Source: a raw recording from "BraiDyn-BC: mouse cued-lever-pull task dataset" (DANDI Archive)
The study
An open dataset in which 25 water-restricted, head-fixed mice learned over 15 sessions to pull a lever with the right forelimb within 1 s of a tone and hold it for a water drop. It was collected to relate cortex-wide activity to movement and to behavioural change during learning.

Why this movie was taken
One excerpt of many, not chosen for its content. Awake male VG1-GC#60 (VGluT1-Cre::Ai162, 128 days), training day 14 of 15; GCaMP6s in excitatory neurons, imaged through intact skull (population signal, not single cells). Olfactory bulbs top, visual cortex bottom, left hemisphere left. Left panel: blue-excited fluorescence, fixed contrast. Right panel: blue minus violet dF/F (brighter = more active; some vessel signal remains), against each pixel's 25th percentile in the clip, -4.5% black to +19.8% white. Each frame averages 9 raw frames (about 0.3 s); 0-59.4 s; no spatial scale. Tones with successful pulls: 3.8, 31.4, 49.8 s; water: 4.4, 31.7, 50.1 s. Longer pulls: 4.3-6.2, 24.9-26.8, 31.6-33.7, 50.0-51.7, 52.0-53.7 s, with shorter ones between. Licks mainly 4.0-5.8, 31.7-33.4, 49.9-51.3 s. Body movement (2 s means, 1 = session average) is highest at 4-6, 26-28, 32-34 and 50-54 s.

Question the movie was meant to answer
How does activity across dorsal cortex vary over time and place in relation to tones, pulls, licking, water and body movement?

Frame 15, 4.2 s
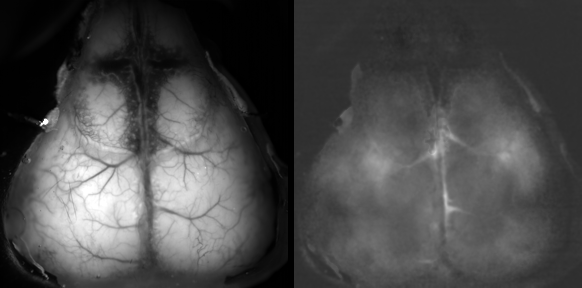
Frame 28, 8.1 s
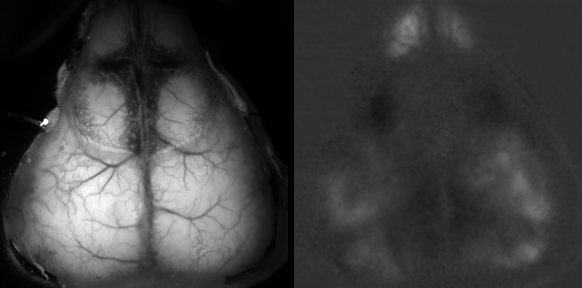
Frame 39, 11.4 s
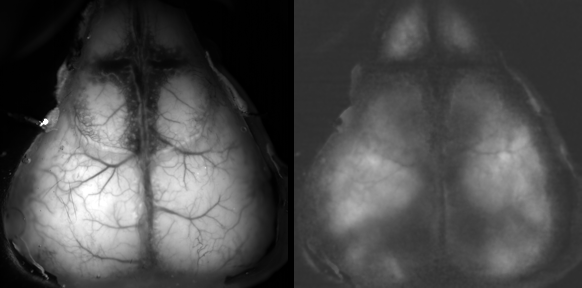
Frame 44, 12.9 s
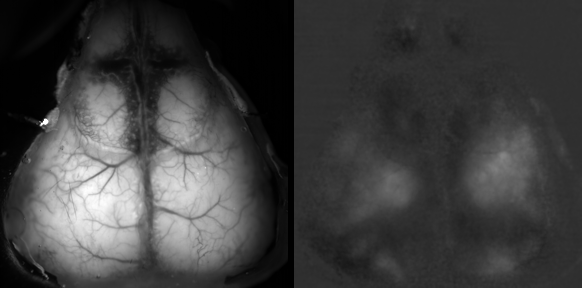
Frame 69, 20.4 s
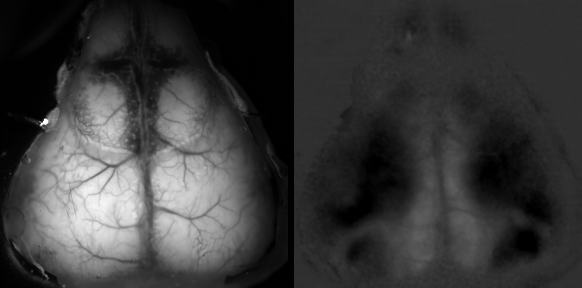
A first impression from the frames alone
Cued pulls start at a forelimb-like focus, while the large uncued pull starts at a more medial focus. Frames: soon after the tones the strongest limb points are compact anterolateral foci on both sides (4.8, 32.1, 50.7 s), and the medial posterior field fills later (6.6, 33.9 s). At 25.2-26.1 s, in the uncued pull, the left peak first appears more medially and posteriorly and grows into the saturated patch; at 40.5 s the right peak is medial too. Counterexample: at 45.0 and 59.4 s the right anterolateral spot is bright without a tone. Inference: pulls with a similar lever record may use different body strategies, with trained cued pulls beginning in the forelimb and some spontaneous pulls beginning with trunk or hindlimb bracing. Licking and differing start states are confounded with cue.

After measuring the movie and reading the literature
Licking, more than cue, tracks limb-cortex pattern
In one mouse, isolated lever pulls made with licking shifted activity toward an outward, probably forelimb, part of limb cortex with a tone (6 of 6) or without one (3 of 4), while isolated pulls with little or no licking did not (0 of 22), so the apparent cued-versus-uncued difference is largely tied to licking.

The tests that would settle cause could not be run: there was no limb video, no 30 Hz data and no atlas fit. Some results also go against a simple rule. Three of three licked pulls that closely followed another pull shifted medially, and two of three other mice do not repeat the link.

What is seen. After all three tones in this movie, the brightest limb-cortex points settle on the same two anterolateral spots. In the large uncued pull at 24.9 s they lie medial and posterior at 25.2-25.8 s. 'Start' is not supported: the two fields reach half-rise together in that pull, and the screen was black-clipped just before it. The forelimb-like spot leads in two of three cued pulls, by no more than a frame.

The cue is probably not the main variable. The uncued pull at 10.4 s, made with licks, peaks on the cued spots. In three clips of this mouse, aligned by vessels, the forelimb-minus-hindlimb index rose by at least 1.0 in 6 of 6 cued pulls, 3 of 4 isolated uncued licked pulls, and 0 of 22 isolated pulls with little or no licking. Including closely spaced pulls gives 3 of 7 licked and 1 of 31 unlicked. Licking stays related to the index after removing pulling, vein and global signals (0.62, 0.42), and after cutting out cue periods (0.39, 0.40). Moving the regions by up to 8 pixels does not remove it (60 of 60).

What is untested. Licking may be a companion, not a cause. The lean is present before four tones, ahead of licking, so waiting or engagement may underlie it; tones follow an enforced pull-free interval. Hindlimb or trunk bracing is a guess.

Could processing have made it? Nine-frame averaging hides order. Black clipping shaped the apparent medial start at 24.9 s. Each clip has its own baseline, which shifts absolute levels but not changes. Wide-field signals mix depths and spread sideways, so the fields overlap. Short excerpts give few events. These could exaggerate, but are unlikely to create, a difference that recurs in two task clips; blood-flow residue is visible but does not account for it.

Generality is weak. One of three other mice, at training day 3, repeats the link.

Nearest known paper opened: PMC9671502, where limb cortex differs between rewarded pulls and random paw movements. What is left as new is a lick-linked limb balance across cued and uncued pulls in one mouse. The source describes one session's pull-aligned maps and, in the parts read, no such comparison. This is a new case of a known principle: accompanying movements shape cortex-wide signals. Cue comparisons in this dataset should match licking.

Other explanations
1. Cue or trained programme as such (0.12). For: cue and licking overlap in 6 of 6 cued pulls; D is already +1.4 to +3.0 in the last second before the four tones with a known run-up. Against: 3 of 4 isolated uncued licked pulls shift alike; lick link survives removal of cue windows. A bias before the tone cannot be a response to it.
2. Waiting or preparatory posture/engagement (0.35 as an added or underlying factor). For: the pre-tone rise; D -0.4 to +1.2 before most uncued pulls after similar pauses, but +2.45 before the licked uncued 32.1 s pull; the enforced 3-4 s interval makes tones partly predictable. Against: four tones, one mouse. This would make licking a marker rather than the driver.
3. Trunk or hindlimb bracing in unlicked pulls (0.3 as a contributor). For: medial peaks; body movement 2.2 at 26-28 s. Against: similar load-sensor values in cued pulls; the published keypoints include no hindlimb. Untested.
4. Blood-flow residue (0.1 as main cause). For: sagittal vein brightens in cued and licked pulls, D correlates with it (0.29, 0.48). Against: lick link survives vessel masking and removal of the vein signal.
5. Starting level or sequence effect: closely spaced pulls begin from a shifted baseline, which may explain their medial change (0.3 as a contributor). Not separately tested.
6. Display clipping: 0.8 that it shapes the apparent 'start' at 24.9 s; 0.1 for the whole effect, as unclipped pulls share it.

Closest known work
NEAREST, opened: PMC9671502 (passages and Fig. 8 section). Widefield calcium imaging of self-initiated lever pulls; limb and motor cortex rise before isolated paw movements but fall seconds before rewarded pulls. Same: goal-directed and random limb acts differ in limb cortex. Differs and left as new: a forelimb-to-hindlimb balance at the pull that goes with licking across cued and uncued pulls, in one mouse.
PMC12307678 (opened): same dataset; pull-aligned averages only in the parts read.
PMC7332290 (opened, passages): licking associated with limb and facial areas extending into frontal motor areas; no lever-pull comparison found.
PMC10986998 (opened, passages): forelimb and hindlimb somatosensory areas contribute most to behaviour-state decoding; no licking or pull comparison found.
PMC10120783 (opened by search words only; abstract): internally versus externally driven locomotion differ, with M2.
PMC9833054 (opened, passages): water reaching with limb ROIs; no matching comparison found.
Musall 2019 (cited by the source, not opened): recalled as the general principle that uninstructed movements dominate cortex-wide signals.

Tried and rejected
Onset order: not resolvable; no medial lead. Vessel masking and removal of vein and global signals: lick link stays. ROI jitter: stays in 60 of 60 sets. Cue windows removed: weaker but stays, 0.39/0.40. Pull duration: long unlicked resemble short unlicked (p=0.59). Response size: large unlicked rest pulls show little or no shift. Lag analysis: peak at licks leading D by 0.3 s with broad shoulders both ways, so order of cause is not settled. Against: closely spaced licked pulls, 0 of 3; rec_16130969 frame-wise and rec_16130790. Could not run: atlas registration, 30 Hz order, limb tracking, force matching.

